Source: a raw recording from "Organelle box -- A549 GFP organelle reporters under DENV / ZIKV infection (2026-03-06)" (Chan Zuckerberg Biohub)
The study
Live human lung adenocarcinoma A549 cells, each well carrying one GFP-tagged organelle marker, were imaged in 3D every 6 h on a spinning-disk confocal, with Dengue virus, with Zika virus, or uninfected (two wells). The collection allows organelles and cell shape to be compared across conditions.

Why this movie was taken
It is one of nine Zika fields (well D5) with this marker; nine Dengue fields (C5) and 18 uninfected fields (A5, B5) share its layout, scale and fixed contrast. It was not chosen for what it shows and may be uneventful. Left: GFP-tagged ATP1B3, a plasma membrane marker, as a maximum projection that may not span the whole cell depth, shown with gamma 0.7; the brightest parts can saturate. Right: label-free phase, one plane, reconstructed from brightfield. 0.353 µm per pixel. Four frames, at 0, 6, 12 and 18 h after the first; filming began a few hours after virus was added, dose not given. No channel reports which cells are infected. Cells can move, divide or detach unseen between frames. Bleaching, drift and focus are uncorrected. Fields of one well may overlap and are not independent replicates.

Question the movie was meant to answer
In a well given Zika virus, do ATP1B3-GFP distribution and brightness, cell shape or cell number change over 18 h, and does any change differ from uninfected wells?

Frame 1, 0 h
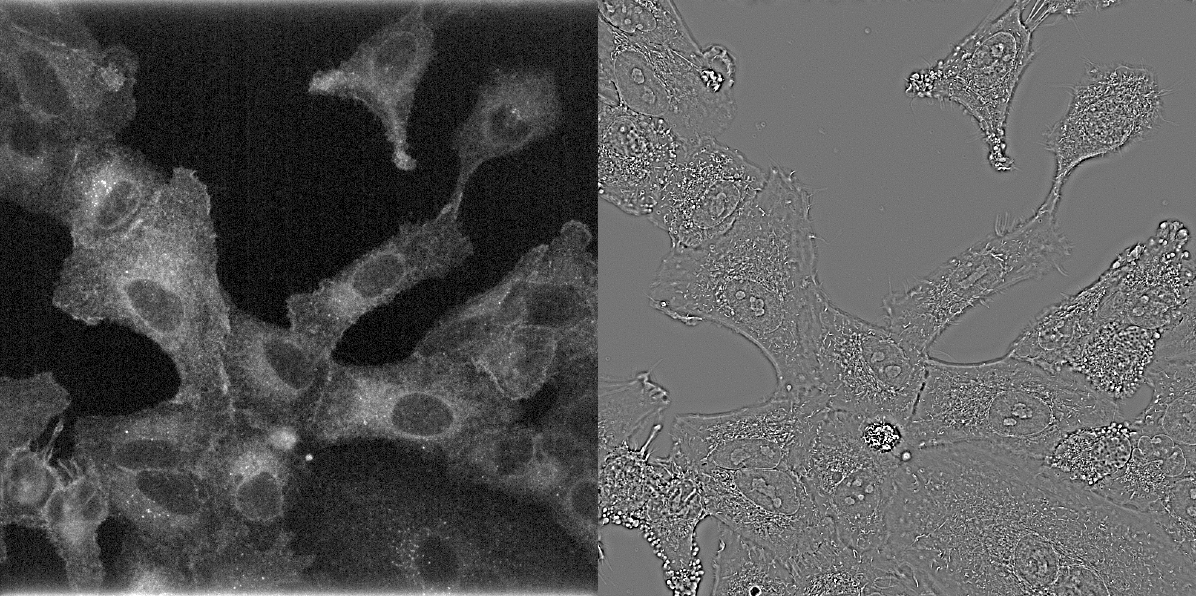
These A549 lung adenocarcinoma cells carry GFP on ATP1B3, the β3 subunit of the Na⁺/K⁺-ATPase, which exports sodium and imports potassium. From other work, β subunits are glycosylated in the ER, where they pair with the catalytic α subunit before passing through the Golgi to the surface; endocytosis returns some pumps inside. Zika also replicates on ER membranes, so infection could disturb pump synthesis or delivery, or kill cells. The experiment tests for such changes, but nothing here identifies infected cells.

The cells form a patchy, mostly spread and adherent layer, with open substrate between groups. ATP1B3 marks ruffled free margins and some cell contacts, but much of it surrounds the nuclei as haze, faint nuclear rims and puncta. The rims suggest an ER pool and the puncta probably Golgi or endosomal carriers, although the projection also adds surface membrane over the cell body. One very large, flat cell is dim, through thinness, low expression or both.

Two elongated cells meet through a narrow process, perhaps left by migration or division. Several cells are densely granular with beaded ends, and a small, rounded granular body may be a dying cell or its remnant. Such stress occurs in uninfected cultures too, so this is a baseline, already hours after virus addition, rather than evidence of infection.

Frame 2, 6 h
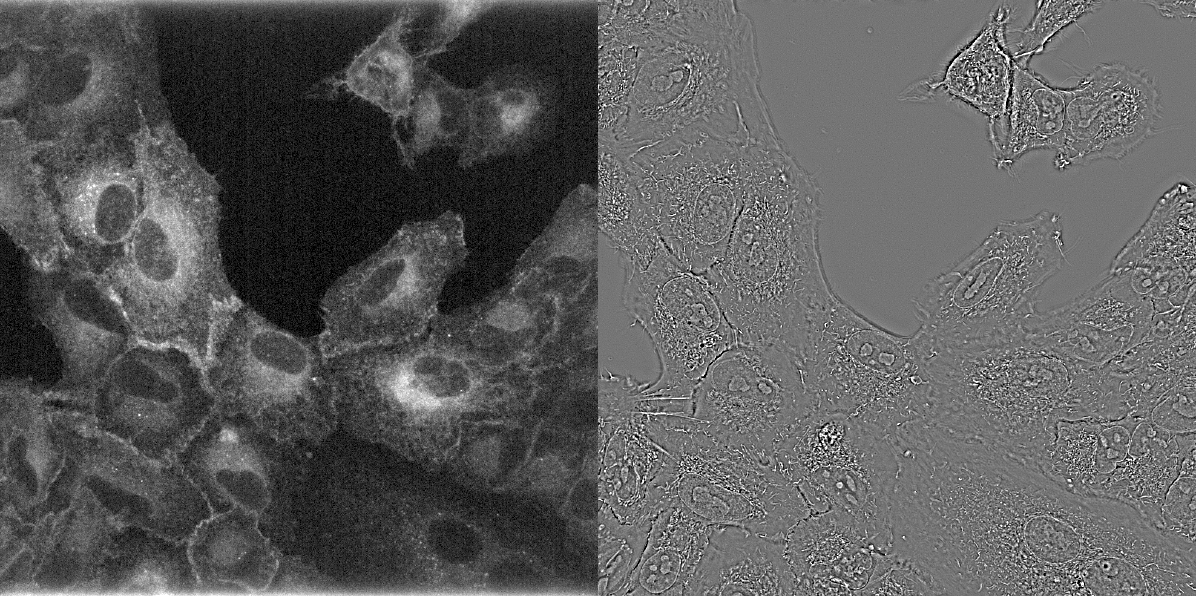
The cells are spreading and knitting into a more continuous layer; cell-free substrate falls from about 11,400 to 6,700 µm². The elongated cell has shortened and broadened against its lower neighbours, closing the gap beneath it, and cells have filled much of the opening on the opposite side of the large bright cell. ATP1B3 now forms bright ribbons where that cell meets its neighbours. This fits pumps held at lateral membranes, but folded or overlapping membranes summed in projection would look similar.

A cell in the lower sheet has gained a bright ATP1B3 patch against its nucleus, whose outline has gone from a smooth oval to notched and lobed. Smaller patches lie in two cells of the upper cluster. They could be Golgi or recycling membranes, or ER-held pumps gathered to one side. Zika is known to compact the ER beside the nucleus within about 12 h in another cell line [PMC8699624], but ordinary shape change could also do this, so three cells prove nothing yet.

The narrow process has gone, and the upper cells now form a cluster of three; migration or an unseen division could explain this. One of them has contracted onto retraction fibres. Densely granular, beaded cells are fewer, suggesting that some recovered, although unseen detachment or movement is possible. The granular body persists, and there is no widespread rounding or loss of cells.

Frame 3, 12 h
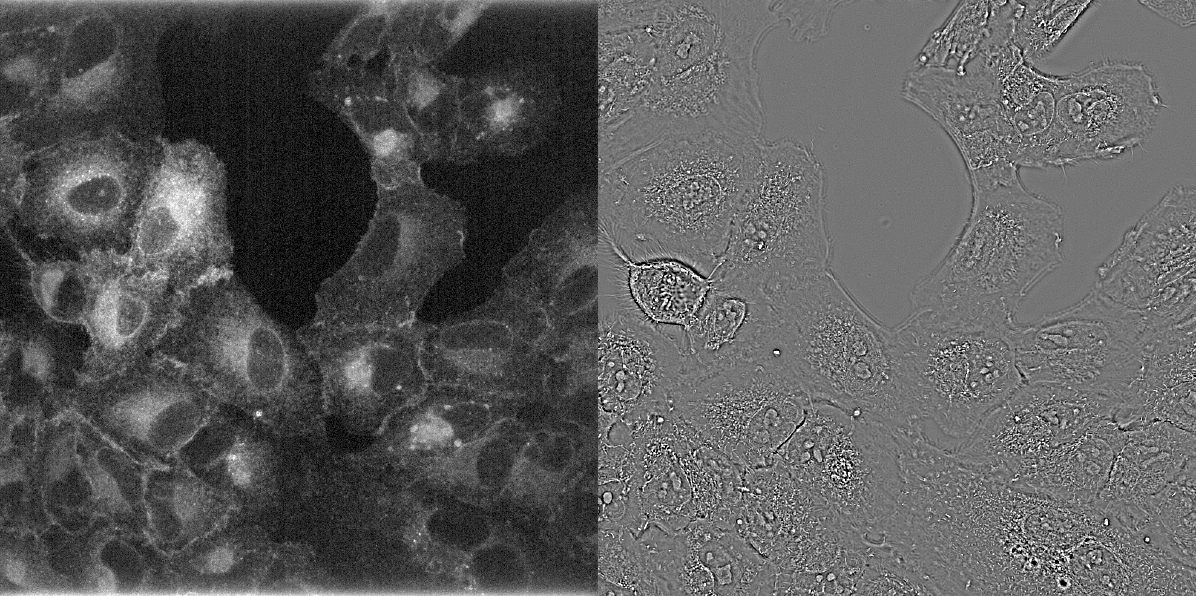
The free margins are advancing and joining across the opening. The cell that protruded from the lower sheet now touches the upper group, whose contracted member has flattened, so a bridge links two formerly separate populations. ATP1B3 still outlines many contacts, and the ragged ribbon below the bright edge cell has shifted as that cell became smaller. Its brighter haze probably reflects thicker cytoplasm, though more synthesis is possible.

The main change is inside the cells: compact ATP1B3 patches now sit beside many nuclei, in the upper group and the lower sheet, and some nuclei are flattened on that side. About ten stand out, against four to six earlier, while uninfected fields show none to four at this time. Golgi or recycling membranes could gather this way, but so could the ER pool: Zika draws ER into a mass beside the nucleus that dents it, early forms appearing by 12 h after infection in one study [PMC8699624] and from about 16 h in another [PMC10754076]. No viral label tests this.

One cell has contracted, leaving retraction fibres beside a small neighbour; similar cells occur in uninfected wells, so this need not be infection. Round, vacuole-like bodies have appeared near the nucleus of the large dim cell. Zika causes vacuolation in some other cells, but nothing here links these to infection. The earlier compact granular body is no longer distinct; a spread cell there has an ordinary field of perinuclear granules and an ATP1B3 patch.

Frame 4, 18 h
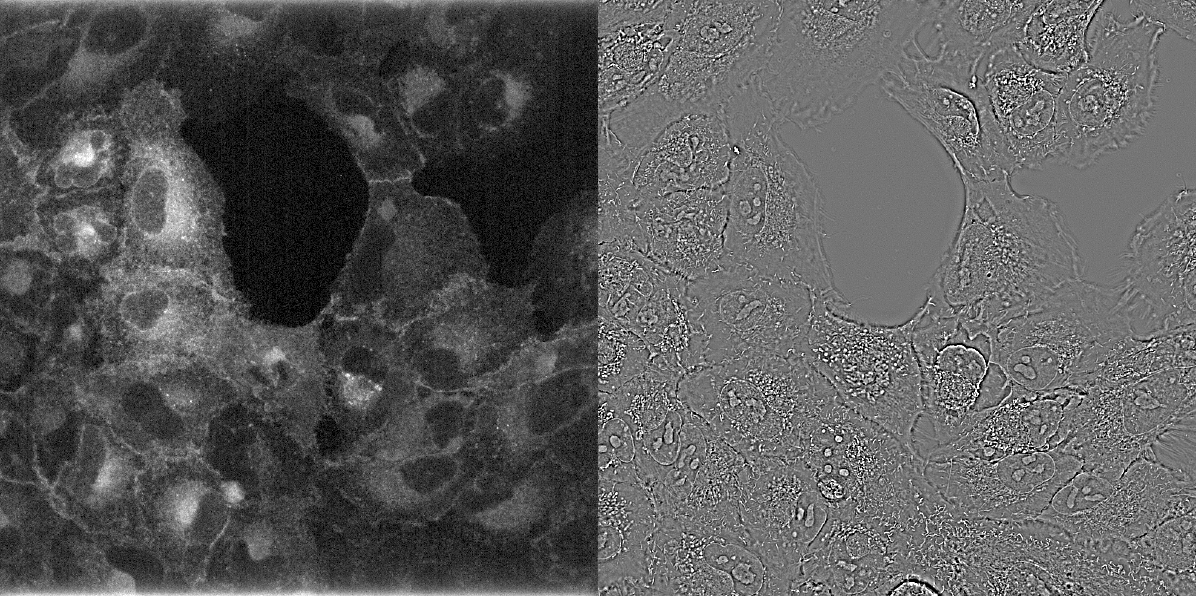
The sheet has closed around the opening: cells have spread across its top and turned the inlet into an enclosed gap of about 3,300 µm². The ragged upper margin suggests lamellipodial crawling. Smooth, concave edges elsewhere probably reflect contractile tension between anchored cells, though actin is unlabelled. The contracted cell with retraction fibres is gone from its place, having respread, moved or detached.

Juxtanuclear ATP1B3 patches persist, about ten, against one or two in each uninfected field examined at this time. Where one cell had a bright ATP1B3 halo around an oval nucleus, two neighbouring cells now each hold a compact patch amid lobed, partly ring-like nuclear outlines. They may be daughters of an unseen division, with abnormal mitosis shaping the nuclei. Zika also gathers ER into spherical or ring-shaped masses that indent the nucleus [PMC8699624], so ATP1B3 still in the ER could be swept into such masses; Golgi membranes remain an alternative.

A cell below the gap has a similar patch beside dark, irregular cavities where an oval nucleus lay before; these may be a folded or lobed nucleus rather than vacuoles. Its neighbour has drawn into a rounded body, with its patch pressed against the nucleus. A compact granular body rich in ATP1B3 signal again lies over the lower sheet, beside a nucleus with four round nucleoli. The large dim cell's nuclear region has moved to the edge of the field, so the fate of its round bodies is unknown. Contacts still carry ATP1B3 and most cells remain spread, so the change is within cells, without general cell death.

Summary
ATP1B3 is the β3 subunit of the Na⁺/K⁺-ATPase. From other work, β subunits pair with the catalytic subunit in the ER, travel through the Golgi to the surface and are partly internalised again, so the signal reports surface membrane, ER and trafficking stores. At 0 h the A549 cells formed a patchy layer, with ATP1B3 at margins and some contacts and as perinuclear haze, nuclear rims and puncta. By 6 h the cells had spread and closed gaps, with ATP1B3 ribbons at contacts and bright patches beside a few nuclei, one of them newly lobed. By 12 h a cell bridged two populations, and about ten compact patches lay beside nuclei, some flattened on that side. One contracted cell showed retraction fibres. By 18 h cells had enclosed the remaining opening, and patches persisted, some beside lobed or ring-like nuclear outlines. Crawling and contractile edges probably drove closure, with division possibly adding cells. Most cells stayed spread and adherent.

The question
Yes for ATP1B3 distribution, tentatively. By the same count, juxtanuclear patches rise from 4 to 10 here and from 0 to 11 in a second Zika field over 18 h, but stay at 0 to 4 without rising in four fields from the two uninfected wells. The gap narrows at the strictest threshold. Uninfected cells sometimes show patches too, so they are not specific to infection. Both Zika fields come from one well, so a well effect is not excluded. Brightness does not clearly change: mean signal over cells is nearly the same at 0 and 18 h, though some cells brighten. Spreading is shared with controls: cell cover rises from about 70 to 86% here and from 63–78 to 86–98% in uninfected fields. Nuclei in view rise from roughly two dozen to over thirty by eye; division, migration and drift cannot be separated. Contracted, fibre-edged cells occur in both conditions, and no widespread rounding or loss appears. The similar closure in controls makes crowding alone an unlikely cause of the patches, but infected cells are unmarked, so a Zika cause is likely rather than shown.

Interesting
1. Juxtanuclear ATP1B3 patches become commoner from 6 to 18 h in the Zika well, some denting or lobing the nucleus. Zika concentrates ER beside the nucleus, usually in a ring or ball that makes the nucleus bean-shaped [PMC8699624], with clusters rising from about 16 h after infection [PMC10754076]. Newly made pumps still in the ER may therefore mark viral replication compartments; Golgi or recycling membranes, or recent division, are alternatives. I am confident of the patches, moderately of the difference from uninfected fields, unsure of the compartment. Co-label ER, Golgi and double-stranded RNA, and compare surface with internal ATP1B3 in infected cells.

2. A compact granular body with strong ATP1B3 signal appears free or superficial at 0 h and lies against a spread cell at 6 h. It is not distinct at 12 h, and a similar body appears at 18 h beside a nucleus. It may be dying-cell debris held or engulfed by a neighbour, or two unrelated bodies. Confidence is low, because identity across gaps is uncertain. Image every few minutes with lysosome and phosphatidylserine labels.

3. The opening's edge combines ragged, advancing margins with smooth concave arcs (12 and 18 h). Similar closure occurs in uninfected wells, so it is probably normal A549 behaviour. Crawling and actomyosin tension may share the closure. Confidence is moderate for the shapes, low for the mechanism. Image actin and myosin, then inhibit Arp2/3 or myosin II.

